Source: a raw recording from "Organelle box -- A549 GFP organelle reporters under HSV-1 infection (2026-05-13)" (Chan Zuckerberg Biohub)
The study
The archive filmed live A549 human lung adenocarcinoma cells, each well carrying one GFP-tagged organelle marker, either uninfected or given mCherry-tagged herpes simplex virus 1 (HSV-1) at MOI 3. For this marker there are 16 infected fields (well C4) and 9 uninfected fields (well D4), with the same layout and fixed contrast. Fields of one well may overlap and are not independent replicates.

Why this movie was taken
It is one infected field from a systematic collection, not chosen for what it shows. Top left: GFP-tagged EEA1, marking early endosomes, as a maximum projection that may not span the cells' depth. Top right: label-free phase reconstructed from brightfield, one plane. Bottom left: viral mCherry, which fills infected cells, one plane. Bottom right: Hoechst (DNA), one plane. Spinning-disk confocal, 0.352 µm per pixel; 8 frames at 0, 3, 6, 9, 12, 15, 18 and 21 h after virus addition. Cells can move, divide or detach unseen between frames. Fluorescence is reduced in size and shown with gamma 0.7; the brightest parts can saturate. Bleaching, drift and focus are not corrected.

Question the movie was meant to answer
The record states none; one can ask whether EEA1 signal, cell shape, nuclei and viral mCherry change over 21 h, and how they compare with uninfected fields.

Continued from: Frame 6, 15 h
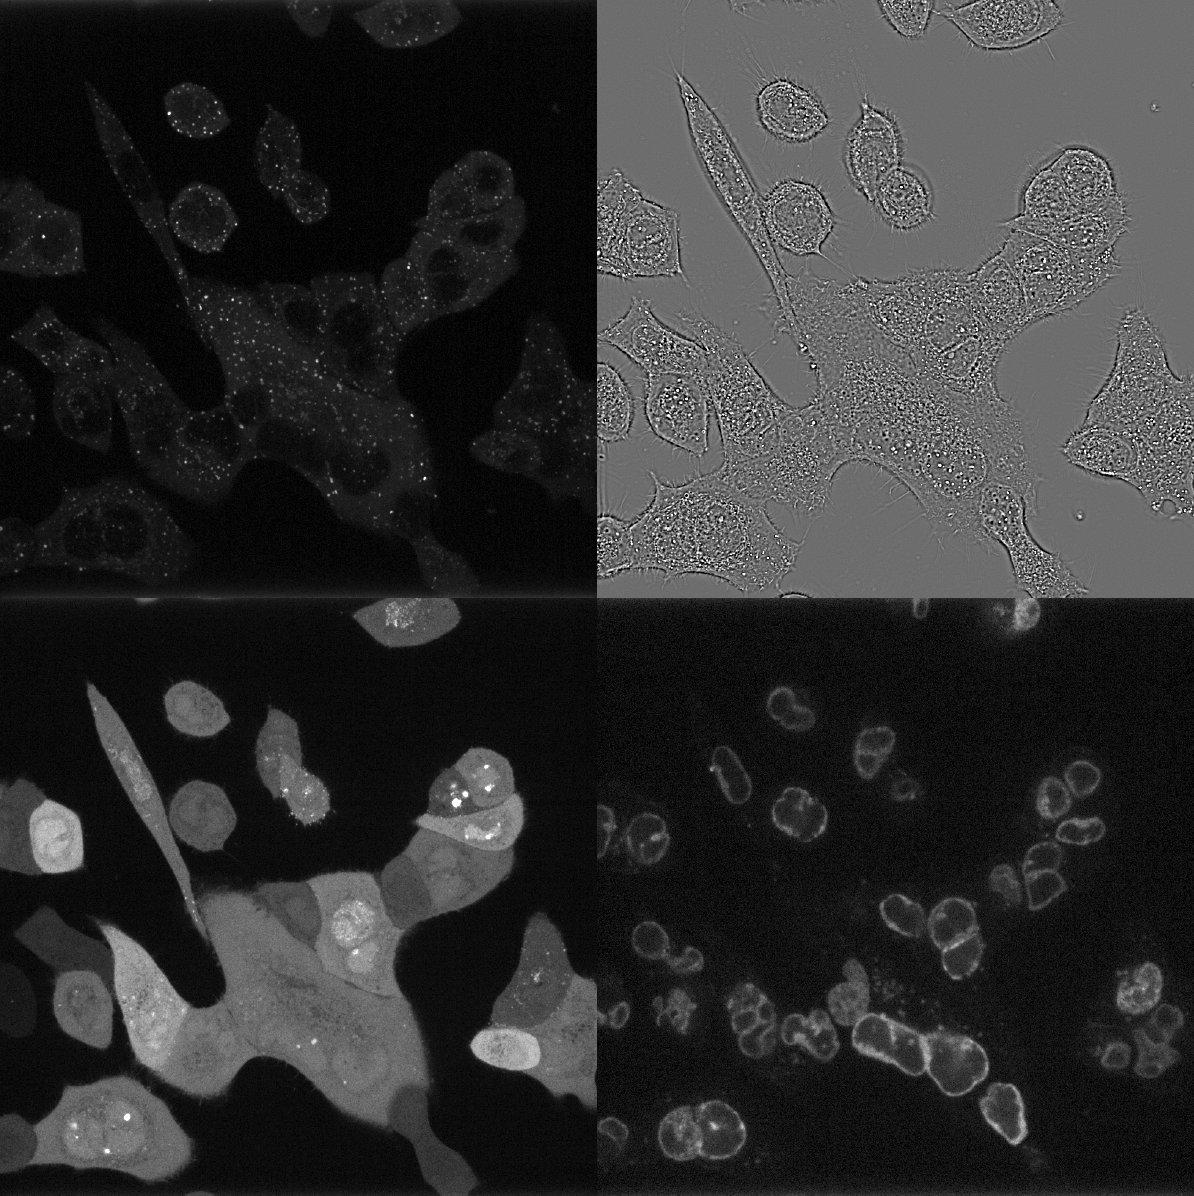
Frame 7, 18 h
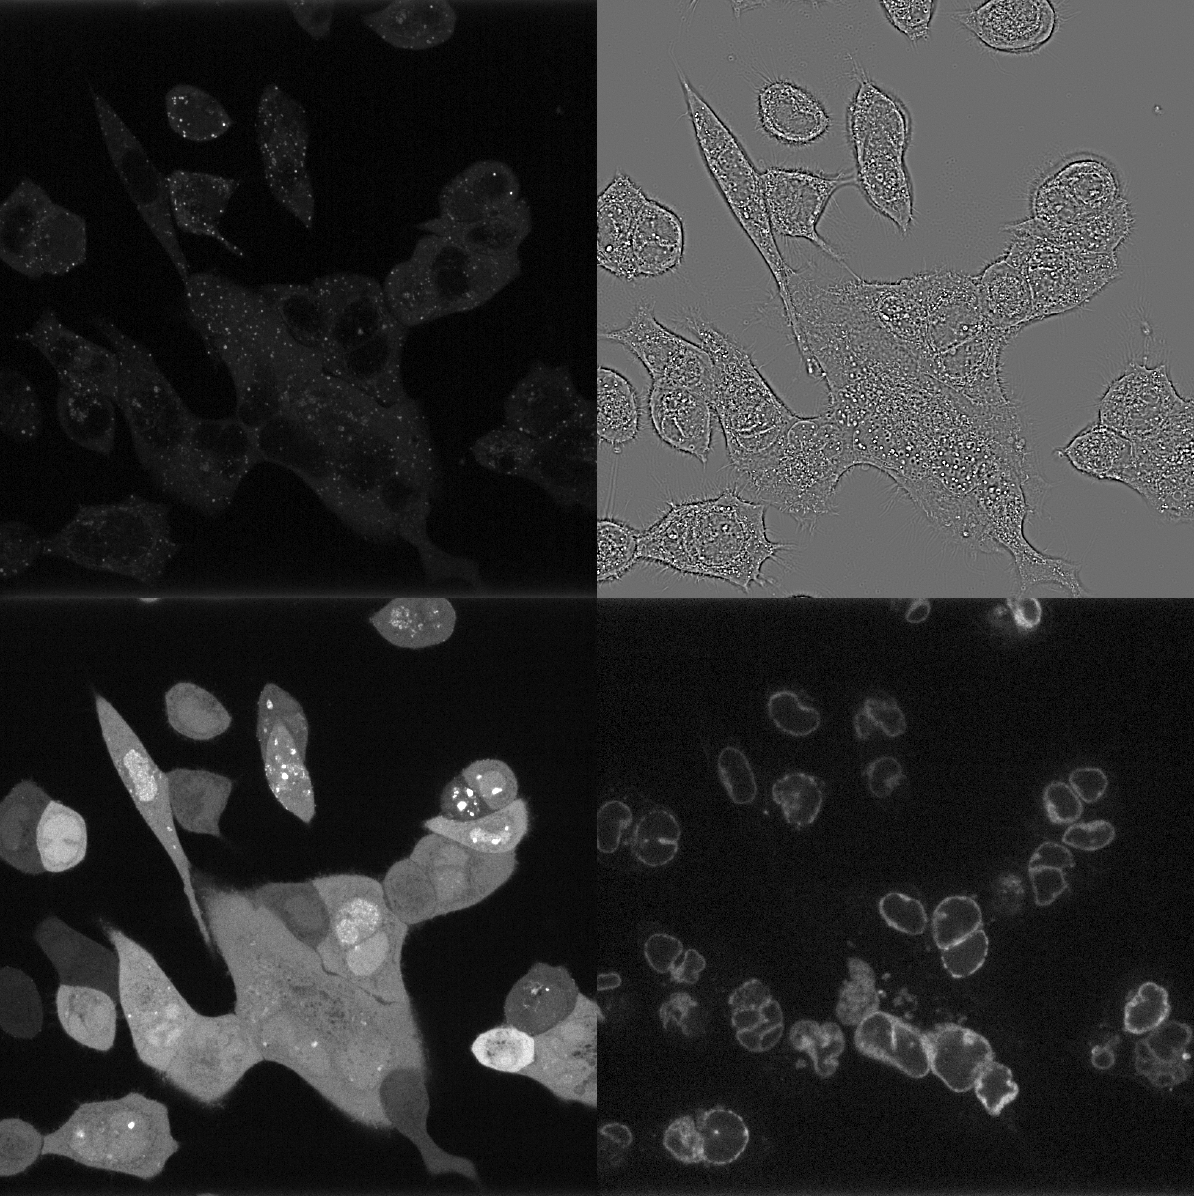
HSV-1 infection has moved further into its late phase. Reporter now packs the long thin cell's nucleus as coarse grains and fills more of the granular nucleus above the giant cell, while its partner stays smooth apart from its small spot. Their DNA remains rimmed, so this fits advancing viral assembly or aggregation without distinguishing them.

The reporter difference between the tapered cell and its neighbour at the giant cell's flank has shrunk because the neighbour rose by about a third while the tapered cell stayed level. With no loss from the brighter cell, continued synthesis in a later starter is a sufficient explanation, and mixing gains no support. The flank cell is now also slightly brighter than the giant. Clefts between the giant cell and the cell above argue against fusion there.

Infected cells still reshape: the overlapping upper pair has elongated and gained large reporter spots, a rounded neighbour has become angular and tethered, and others have retracted. Reporter-excluding holes in the giant cell and two right-hand cells suggest vacuoles. The nucleus of the dim cell at the giant cell's tail has crumpled, perhaps from injury or compression.

EEA1 puncta dim further in the giant cell and in the upper pair alike. Uninfected cells still show no such decline, so the loss follows infection rather than bleaching alone, although its mechanism is not shown.

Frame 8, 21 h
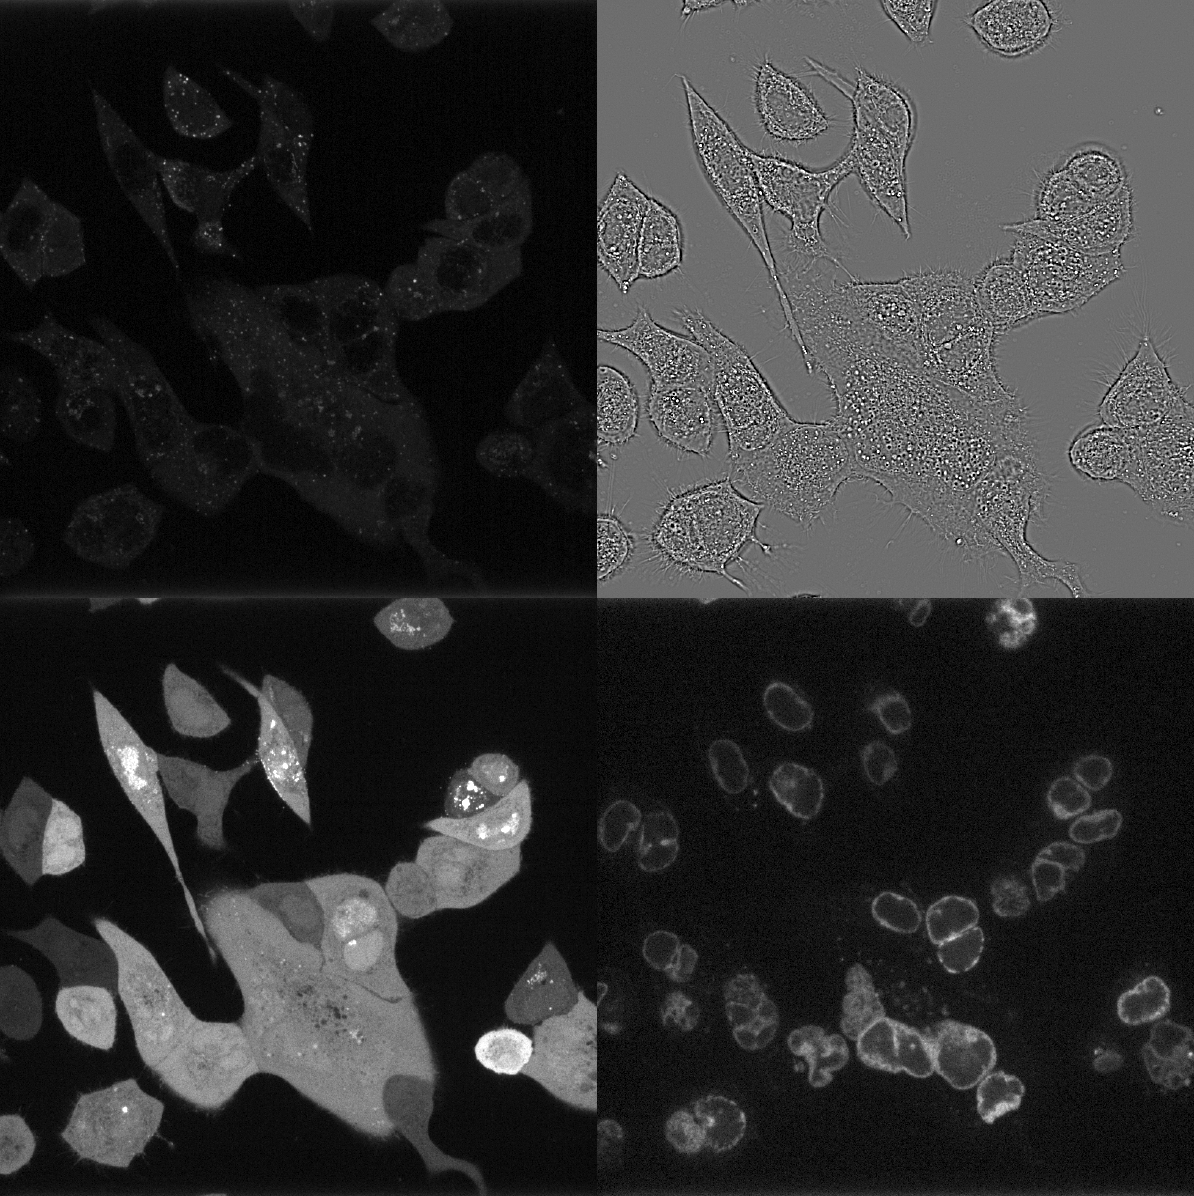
Late HSV-1 infection is still reorganising these cells without visible mass lysis. In the long thin cell, the nuclear reporter has gathered from separate grains into a brighter mass. The partner of the granular nucleus stays smooth, with the single spot it has carried since 15 h now more compact and distinct. Viral assembly sites or aggregated reporter could both explain this.

The giant cell's reporter-excluding holes are larger and clearer, supporting swelling vacuoles, and the crumpled nucleus in the tail cell persists. The flank cell has risen to about a fifth brighter than the giant and keeps a faint border, so these two are not freely sharing cytoplasm. The lobed nucleus enclosed in the giant cell's even mCherry is still textured beside its two rimmed nuclei, so viral remodelling has remained confined to individual nuclei. Sharp steps elsewhere show that many neighbours remain separate.

Adhesion remains dynamic: the angular cell has extended arms toward neighbours and one of the upper pair has grown a thin process, while the brightest right-hand cell has rounded around a small, dim nucleus, possibly dying.

EEA1 puncta are finer and dimmer again, in the giant cell and in the upper pair. Discrete endosomes nevertheless survive. Uninfected cells keep bright puncta at 21 h and continue to divide, so the decline accompanies infection and bleaching alone cannot cause it.

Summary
HSV-1 delivers its genome to the nucleus, where viral expression and replication remodel the host cell. EEA1-marked early endosomes meanwhile sort surface cargo. At 0 h the A549 cells formed a patchy, flat sheet with abundant endosomes and no visible mCherry. By 3 h edges had retracted, endosomes were fewer and brighter, and two or three cells were faintly positive. By 6 h the sheet had broken into compact cells, about a dozen expressed reporter, and many positive cells had DNA rims around dark nuclear interiors, as expected if replication compartments displace chromatin.

Expression reached nearly every cell by 9 h and then deepened unevenly. The giant cell, blebbed at 6 h, had lengthened by 9 h, probably merging with a neighbour, and was broadly spread at 12 h with two swollen, rimmed nuclei. From 12 to 21 h reporter gathered over some nuclei, others stayed smooth, and vacuole-like holes grew in the giant cell. EEA1 puncta became dimmer and finer but persisted. Cells kept extending and retracting without visible mass lysis.

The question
All four change here, and the uninfected fields examined behave differently. Viral mCherry is absent at 0 h, patchy at 6 h, widespread by 9 h and strong at 21 h; uninfected cells stay dark. Nuclei go from textured ovals to hollow rims: by one measure about a quarter are hollow at 6 h, half at 12 h and 60% at 15 to 21 h, against at most 7% at any time in three uninfected fields. Infected cells go from sheet to compact cells by 6 h, then partly re-spread, while uninfected cells stay attached, divide and close their gaps. EEA1 puncta that are still detected lose about 80% of the brightness of the brighter ones (90th percentile) between 0 and 21 h and become sparser. Two other infected fields lose about two-thirds; uninfected fields lose roughly 10 to 25%, mostly in the first hours, then hold steady. Bleaching alone therefore cannot explain the loss, but host shutoff, altered EEA1 recruitment and changes in cell thickness remain unseparated. The comparison rests on one infected and one uninfected well, so a well or handling difference is not fully excluded.

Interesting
1. Cells contracted before detectable reporter, and the giant cell then re-spread while mCherry-positive (6 to 12 h). Uninfected cells did not contract, and one giant-cell nucleus was already rimmed at 6 h while its reporter was dark, so an early viral effect is likely. Inoculum effects remain possible. Mock inoculation, UV-inactivated virus and actomyosin inhibitors would help separate these.

2. Nuclear remodelling and reporter behaviour are partly uncoupled. The dim tail cell's nucleus was rimmed by 12 h. In the cell above the giant one, one nucleus turned granular while its partner stayed smooth apart from a single spot. Inside the giant cell's even mCherry, two nuclei hollowed while a lobed third stayed textured to 21 h. Nuclei may progress independently, or reporter may aggregate locally. The differences are clear, but whether these nuclei truly share one cytoplasm is not. Staining for ICP8 and capsids with a membrane marker would test this.

3. Fusion probably occurred once. Between 6 and 9 h the giant cell came to occupy a separate dark neighbour's place, enclosing what appears to be its nucleus with no mCherry border. The flank cell is different: it matched the giant at 15 h but was about a fifth brighter at 21 h and kept a border, and the tapered cell beside it lost no reporter from 15 to 18 h while the flank rose, so late synthesis explains it better than mixing. Photobleaching one part and watching the other for loss would test continuity.

